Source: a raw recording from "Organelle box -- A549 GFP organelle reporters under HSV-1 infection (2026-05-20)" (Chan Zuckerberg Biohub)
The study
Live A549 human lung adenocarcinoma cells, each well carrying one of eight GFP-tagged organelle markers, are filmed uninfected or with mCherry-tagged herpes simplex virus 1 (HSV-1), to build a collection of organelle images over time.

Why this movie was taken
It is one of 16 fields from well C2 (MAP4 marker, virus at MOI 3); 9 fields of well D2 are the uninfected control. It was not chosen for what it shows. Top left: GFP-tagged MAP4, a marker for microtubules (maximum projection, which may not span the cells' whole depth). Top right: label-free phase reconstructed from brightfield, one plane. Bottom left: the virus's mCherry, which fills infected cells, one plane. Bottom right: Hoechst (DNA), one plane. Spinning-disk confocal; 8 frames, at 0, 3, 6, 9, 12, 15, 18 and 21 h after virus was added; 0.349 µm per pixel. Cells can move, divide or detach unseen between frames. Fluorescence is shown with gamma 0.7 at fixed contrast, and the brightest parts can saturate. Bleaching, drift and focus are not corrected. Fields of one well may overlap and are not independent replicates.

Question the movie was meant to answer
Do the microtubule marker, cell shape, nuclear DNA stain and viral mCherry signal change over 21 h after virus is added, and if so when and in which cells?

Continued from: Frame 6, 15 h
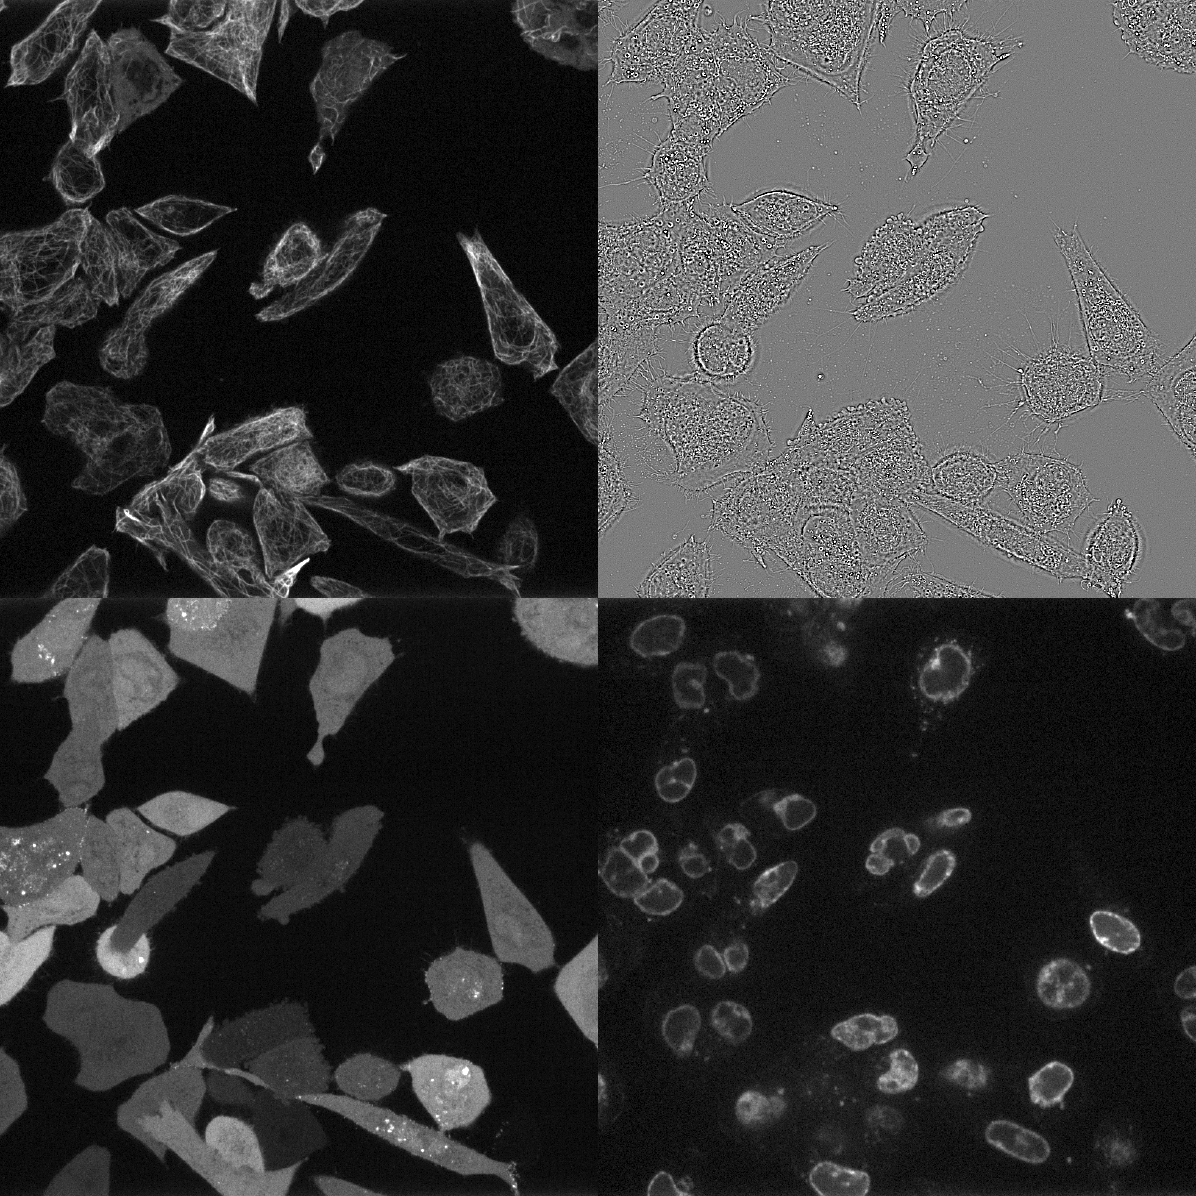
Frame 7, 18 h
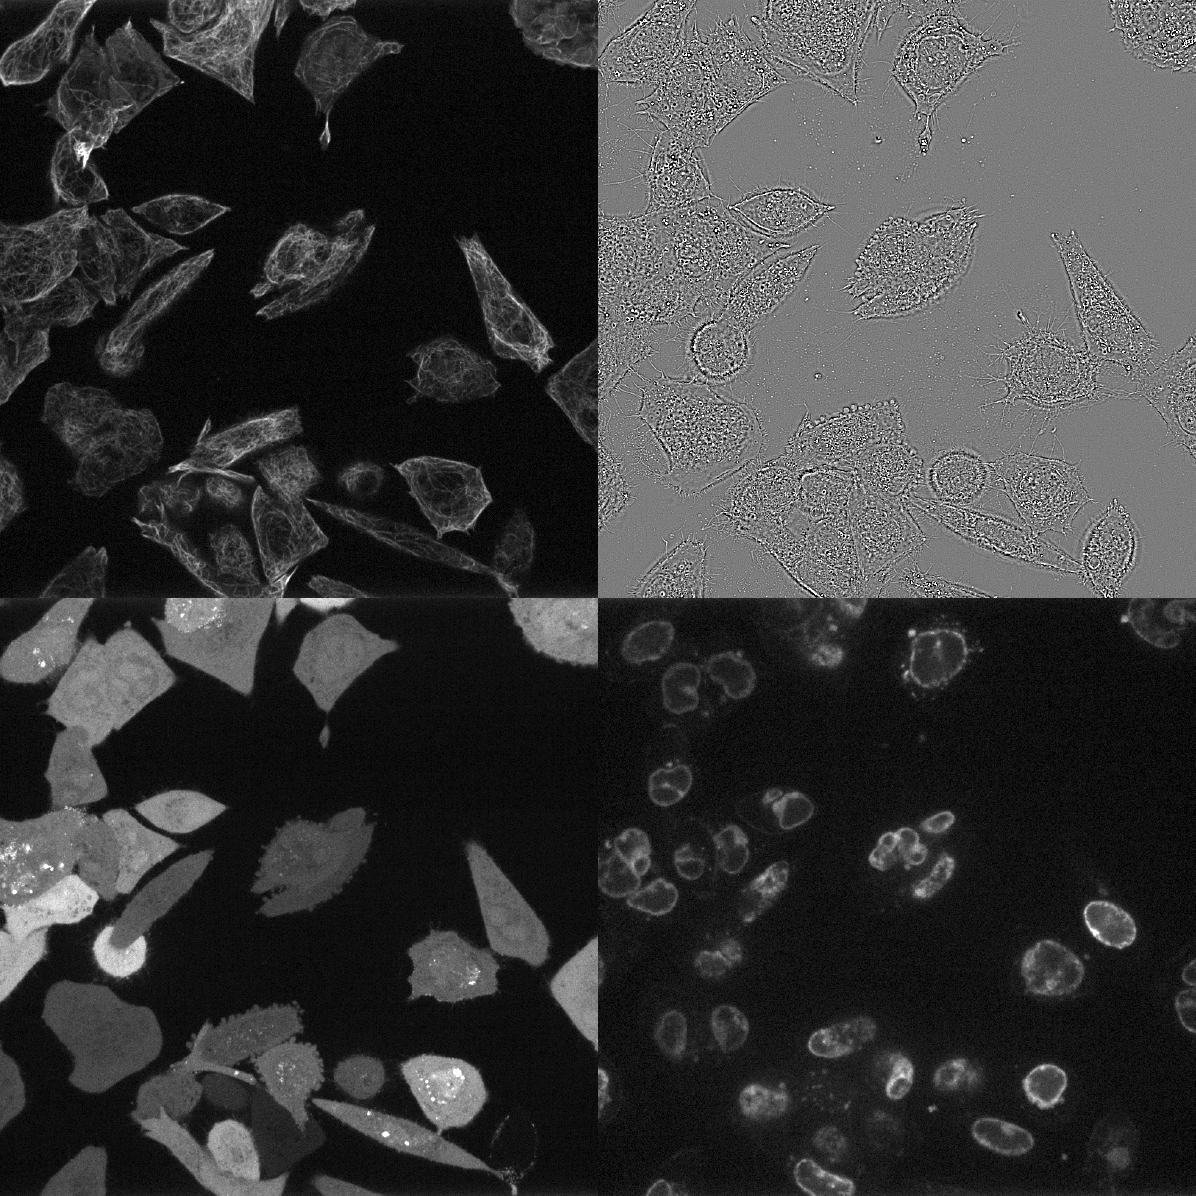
Viral protein keeps accumulating fastest in cells that started late, so neighbours change rank. Of the two upper-left neighbours, the left one was at about three-quarters of the other's mCherry at 15 h and is now about a third brighter, while the right one has stayed level. Their levels look close, but two nuclei in one similar glow is what overlapping cells with crossing expression would give, and there is no sign that cytoplasm has mixed. Filaments now lie over the cell that had been hazy, probably because the left cell overlaps it. The compact cell below is dimmer than both. The central group has closed its notch, and its left cell has drawn level with or slightly passed the former bright strip.

Two cells in the lower cluster gain mCherry and separate; their free edges still bleb, as they did when mCherry was barely detectable, so blebbing is not specifically late. Thick microtubule bundles nearby thin, and a small oval neighbour rounds up. Rounding is not one-way: the right-hand disc has respread into an angular shape, with filaments intact and a stronger chromatin rim.

One lower-right cell still lacks cytoplasmic mCherry, yet mCherry specks outline it, perhaps virus or debris on its surface.

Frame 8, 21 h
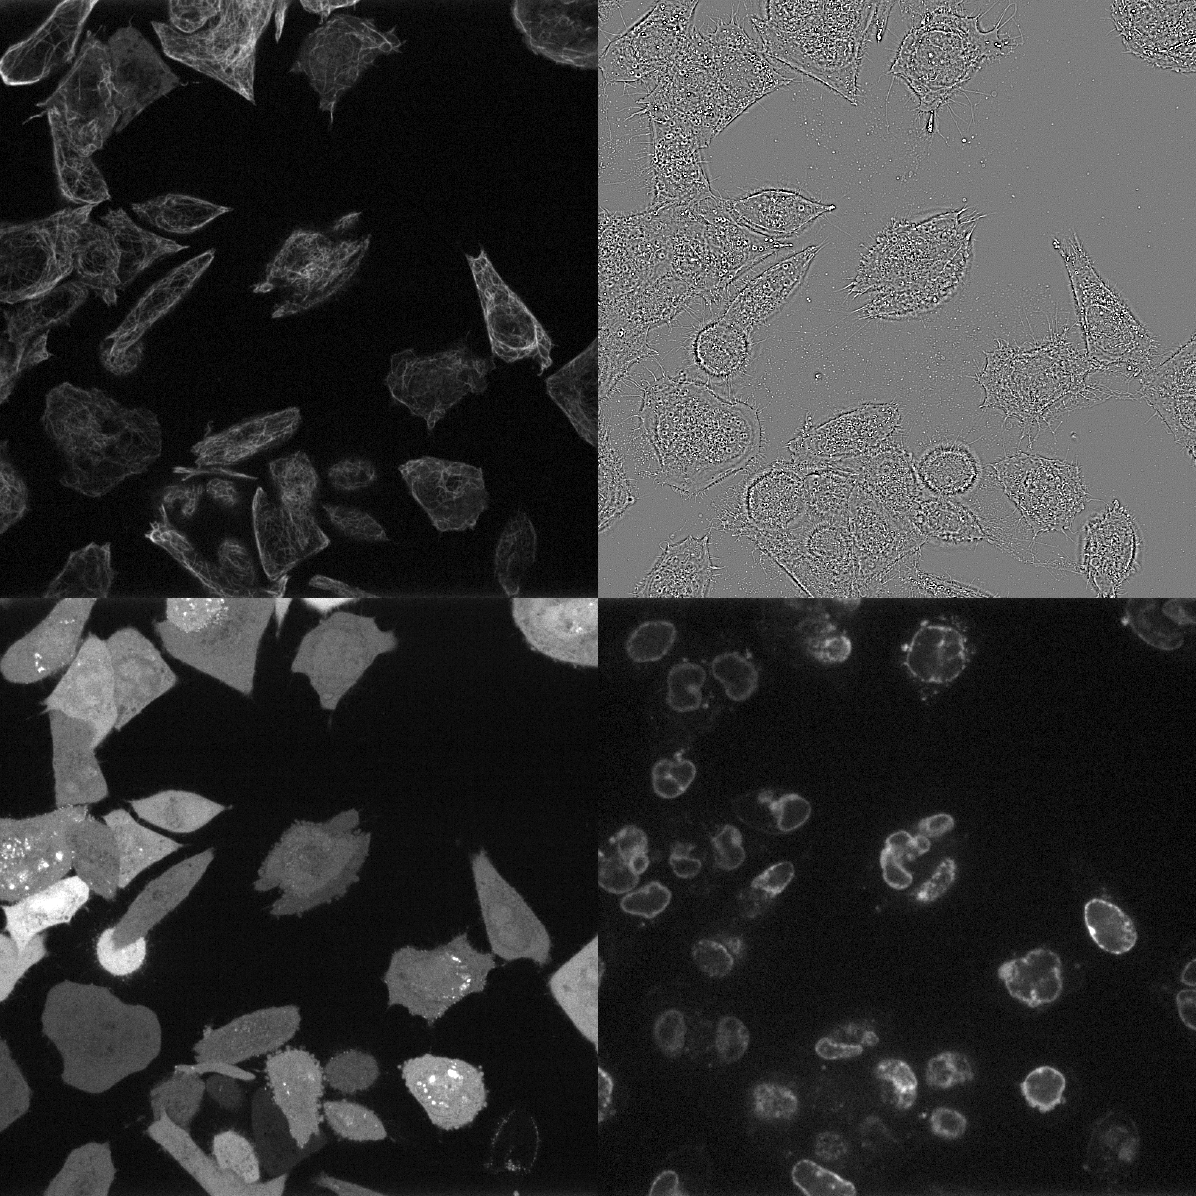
Neighbouring cells keep separate pools of viral protein to the end. The left upper-left cell has gone on accumulating mCherry and is now about half as bright again as its neighbour, with a sharp boundary between them, and MAP4 is filamentous in one cell but hazy in the other. In the central group the left cell now clearly outshines the former bright strip. Unequal levels at contact argue against fused cytoplasm in either place.

Late infection has otherwise slowed into remodelling, with mCherry nearly level in most cells. The long lower spindle has collapsed into a small oval, leaving a thin retraction fibre, and the upper speck-bearing cell has pulled in most of its beaded tail. The right-hand cell instead keeps spreading toward its neighbour, from about 650 to 800 µm². One lower-cluster cell has lost its blebs while an adjacent cell still blebs, so blebbing need not mean imminent death.

Microtubules persist, though they look sparser in several cells. Chromatin rims remain, and the central lobed nucleus now appears horseshoe-shaped. The lower-right cell still lacks cytoplasmic mCherry, so detectable infection is not universal.

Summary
HSV-1 expresses and replicates its genome in the nucleus, while microtubules, marked here by MAP4, carry cargo and support cell shape. At 0 h the A549 cells formed a patchy sheet with long filaments, textured nuclei and no detectable mCherry. By 3 h the sheet was contracting, with one cell clearly but faintly positive and two barely so. By 6 h it had broken into spindles and compact, often blebbing cells, with viral expression detectable in roughly half, mostly very dim; the brightest cell had a sharp chromatin rim and edge-weighted microtubules. Viral expression reached most cells by 9 h and nearly all by 12 h, at very different levels. Chromatin thinned inside many nuclei and gathered into rims or bands, probably displaced by viral replication compartments. From 15 to 21 h some cells retracted or rounded while others respread, and several late-starting cells overtook brighter neighbours. Microtubules were remodelled and locally sparse or hazy, but filaments persisted in most cells. Most cells stayed attached, so general lysis was not seen.

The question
Largely yes. All four readouts change. Shape changes first, by 3 h; mCherry begins in a few cells at 3 h, spreads by 6–9 h and is nearly universal by 12 h. Chromatin rims are clear in the brightest cell at 6 h and in many cells by 9–12 h. Microtubules bundle or form frames by 6 h, then loosen or thin unevenly through 21 h. The 0, 6, 12 and 21 h frames show this best. Chromatin change accompanies viral expression most closely, though not cell by cell; contraction often precedes detectable mCherry. The uninfected fields examined stay mCherry-negative, close their gaps, keep textured nuclei with few rims and gain nuclei (35 to 48 in one field, against 36 to 33 here), so these shape and chromatin changes go with the infected well; with one control well, a handling difference is not excluded. Overall MAP4 dimming is not specific: from 12 to 21 h it falls at least as much in uninfected fields, where bleaching, focus and crowding could contribute.

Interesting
1. One lower-right cell lacks cytoplasmic mCherry at 21 h, yet specks outline it. It may have escaped infection or be blocked after virus attaches; at a true MOI of 3, about 5% of cells would escape by chance, one or two in this field. Its faint signal barely rises, so its negativity is fairly sure, although its raised, blurred nucleus means one plane may miss some signal; the cause is unknown. Stain for capsids, viral genomes and ICP4.

2. Neighbours swap rank in viral expression. One upper-left cell goes from about 4% of its neighbour's mCherry at 9 h to about 1.5 times it at 21 h, and a central cell likewise overtakes the strip beside it. A later start followed by faster or longer synthesis is likely, perhaps from viral dose or cell state; confidence in the crossing is high, in the cause low. For a short time crossing levels imitate cell fusion. Test with denser time points, genome counts per cell and a membrane marker.

3. Contraction comes before the reporter, here and in two other infected fields, but not in the uninfected ones. Early viral proteins, incoming virion components or something in the inoculum could cause it. Confidence in the order is high, in the cause low. Compare UV-inactivated virus, a matched mock inoculum and actomyosin inhibition.

